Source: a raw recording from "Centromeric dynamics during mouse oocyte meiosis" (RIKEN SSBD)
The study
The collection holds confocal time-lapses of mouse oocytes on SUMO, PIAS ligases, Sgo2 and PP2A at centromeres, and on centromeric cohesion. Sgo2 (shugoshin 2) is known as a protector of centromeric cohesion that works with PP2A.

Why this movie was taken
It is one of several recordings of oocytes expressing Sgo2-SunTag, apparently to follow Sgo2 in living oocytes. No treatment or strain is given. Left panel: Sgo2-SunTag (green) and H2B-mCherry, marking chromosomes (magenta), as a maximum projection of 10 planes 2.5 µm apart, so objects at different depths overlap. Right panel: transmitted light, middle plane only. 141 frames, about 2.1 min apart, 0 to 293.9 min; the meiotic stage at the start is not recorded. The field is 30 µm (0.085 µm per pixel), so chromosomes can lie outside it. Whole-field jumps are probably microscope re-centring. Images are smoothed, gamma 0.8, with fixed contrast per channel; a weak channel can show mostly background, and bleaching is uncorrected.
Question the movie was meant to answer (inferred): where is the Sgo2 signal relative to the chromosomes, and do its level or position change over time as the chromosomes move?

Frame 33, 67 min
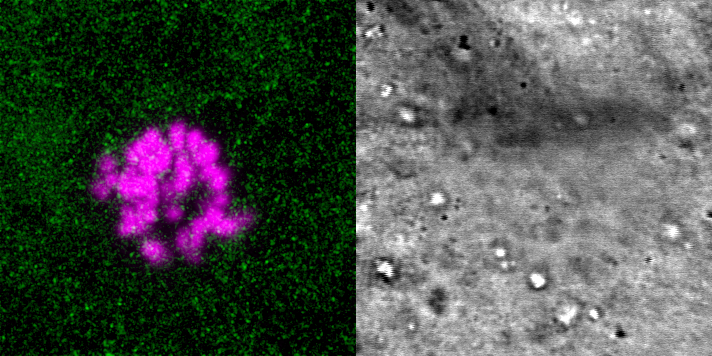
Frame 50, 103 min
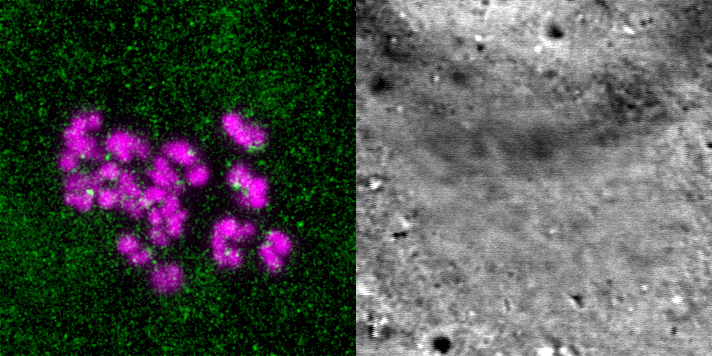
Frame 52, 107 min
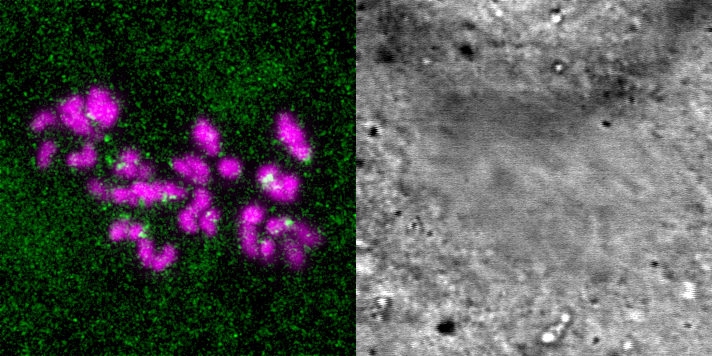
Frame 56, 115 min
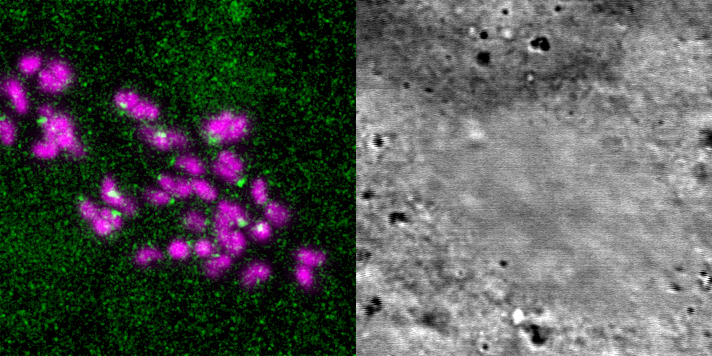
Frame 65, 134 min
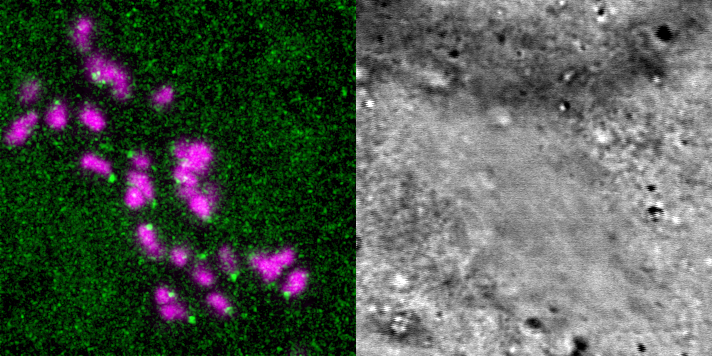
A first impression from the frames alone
Sister chromatids probably separate after Sgo2 has returned, in step with abrupt spreading along one axis. Seen in frames: Sgo2 foci are back by about 76-80 min. About 20 bodies, several crescent-shaped, can be made out at 103 min. By 115 min about 30, mostly smaller, bodies lie along 30 µm or more. Established: Sgo2 with PP2A protects centromeric cohesin, and its presence at centromeres does not prove that cohesin is there. Inference: cohesion was already depleted, perhaps during the earlier Sgo2-free period, and new spindle forces exposed this. Reloaded protector cannot restore cohesin that has been lost. The notes report the separation. The order, with protector back about 30 min before failure and failure starting as the array elongates, deserves separate study. Overlap, or polar-body chromosomes entering the count, could inflate the number of bodies.

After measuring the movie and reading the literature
Sister chromatids part despite the returned protector Sgo2
In two of four filmed mouse eggs, chromosomes came apart into bodies the size of single chromatids on entering the second division; in the one studied here this showed about 25 minutes after the protector Sgo2 returned, probably because the link was already lost, which the movie cannot test.

Rec8, centromeres and treatment were not recorded, so why cohesion failed is untested; and no control oocyte spread as widely as this one. With those limits, the event itself is real in 1 of 1 oocyte timed (L13), and chromatid-sized bodies appear in 2 of 4 oocytes (L13, L22).

A mouse oocyte leaves meiosis I with dyads, two sister chromatids joined at the centromere. Sgo2 protects that link, fades, and returns in meiosis II. In L13 Sgo2 contrast leaves baseline at 74-78 min; the array stretches abruptly from about 103 min, SD 4.6 to 9.6 µm, at constant width. Resolved bodies rise from 22 to 31 while nothing touches the field edge and total H2B changes by 5%. Small isolated bodies rise from 0.6 to 7.4 per frame and median H2B per body falls from 603 to 226. Some larger bodies remain, one tracked dyad gaped and closed again, and the 'before' size depends on threshold, so separation is extensive but not shown to be complete.

Could the maximum projection make this? Scattering 20 intact pre-split bodies in the same footprint never gives a chromatid-sized body; 40 chromatids do. Defocus was not modelled.

The sister movies narrow the claim. Sgo2 returns before the cluster opens in all three, so that order is ordinary. L22 has a ruler of its own: meiosis II bodies carry 0.24 of a bivalent, the single-chromatid value, at a spread (SD 4.3-5.6 µm) like that of L6, whose few isolated egg chromosomes stay dyad-sized, 640. Wide axial spreading is thus not needed for chromatid-sized bodies. My earlier statement that L6 spreads as far as L13 was wrong: the polar body had entered the measurement.

Cohesion lost earlier and revealed by spindle force is the most economical reading, but its timing is weak. Chromatid-sized bodies lie in L13 at 0-4 min and in L22 anaphase, pointing to some loss at anaphase I rather than only in the Sgo2-free interval. Loss after Sgo2 return is not excluded.

The probable source, Ding et al. 2018, could not be opened. The nearest paper opened, PMC12436617, already states that Sgo2 leaves and returns, and that SUMO and PIAS keep cohesin after anaphase I; microtubule-driven scattering after Rec8 loss is published. What I did not find in print, after a limited search, is only the order in one living oocyte: Sgo2 back first, sisters parting later.

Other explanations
(a) Intact dyads merely opened or un-overlapped: 0.12. For: A opens and closes; threshold-sensitive 'before' value; 2-3 larger bodies per frame remain. Against: dyad simulation never gives <350 and the small class lasts to the end. (b) Polar-body chromosomes: 0.03. Against: no edge contact to frame 54, total +5%; entry along depth not excluded. (c) Loss at or before anaphase I as main cause: 0.35. For: chromatid-sized bodies at 0-4 min in L13, and in L22 three of five fading anaphase bodies at 163-279 against bivalents 1012. Against: most L13 bodies then are larger; depth dims some. (d) Cohesin removed after Sgo2 return, Sgo2 failing to protect: 0.2. For: robust protection is reported absent in metaphase II if separase is uninhibited (PMC12436617). No test here. (e) Bleaching or focus: 0.02 (total steady).

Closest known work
Nearest opened: PMC12436617. Same: states that Sgo2 leaves at meiosis I exit and is recruited again toward metaphase II, that cohesin survives between by trace Sgo2 or SUMO, and that uninhibited separase gives single chromatids in this transition. Different: separase perturbation; in the passages read, no order of Sgo2 return and splitting in one living oocyte. What is left as new: that order, in 1 oocyte. PMC9858517 (opened): live eggs with Rec8 degraded lose sister pairing and scatter by dynamic microtubules; induced in metaphase II, no Sgo2 imaging in the passages read. PMC8629431 (opened): centromeric Rec8 cleaved at late telophase I, pericentromeric cohesin kept. PMC8013787 (opened): deprotection in meiosis II. PMC5612927 (abstract only): Sgo2 lost from centromeres and cohesion unprotected in meiosis I after Mps1 inhibition. Ding et al. 2018: not opened.

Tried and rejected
Withdrawn from my first report: 'L6 spreads as widely as L13, SD 9.5 µm'. That jump came from the polar body entering the field; egg-only SD is 3.7-5.6 µm in frames 111-122. L6 after about frame 124 may show the polar body and is not used as egg data (some small bodies there, 24% <350). L3: 7 sightings at 532-1508, six of them 532-728, apparently 1-2 chromosomes. Earlier L3 frames 119-128 gave two sightings near 241-263 among N 3, source (egg or polar body) not resolved: against a clean negative. Raw counts alone rejected (open dyads count twice); H2B not compared in absolute terms between movies. Checks failed and were rerun; 16 and 21 were cut and recomputed. L22 anaphase small bodies count against loss only in the Sgo2-free interval.

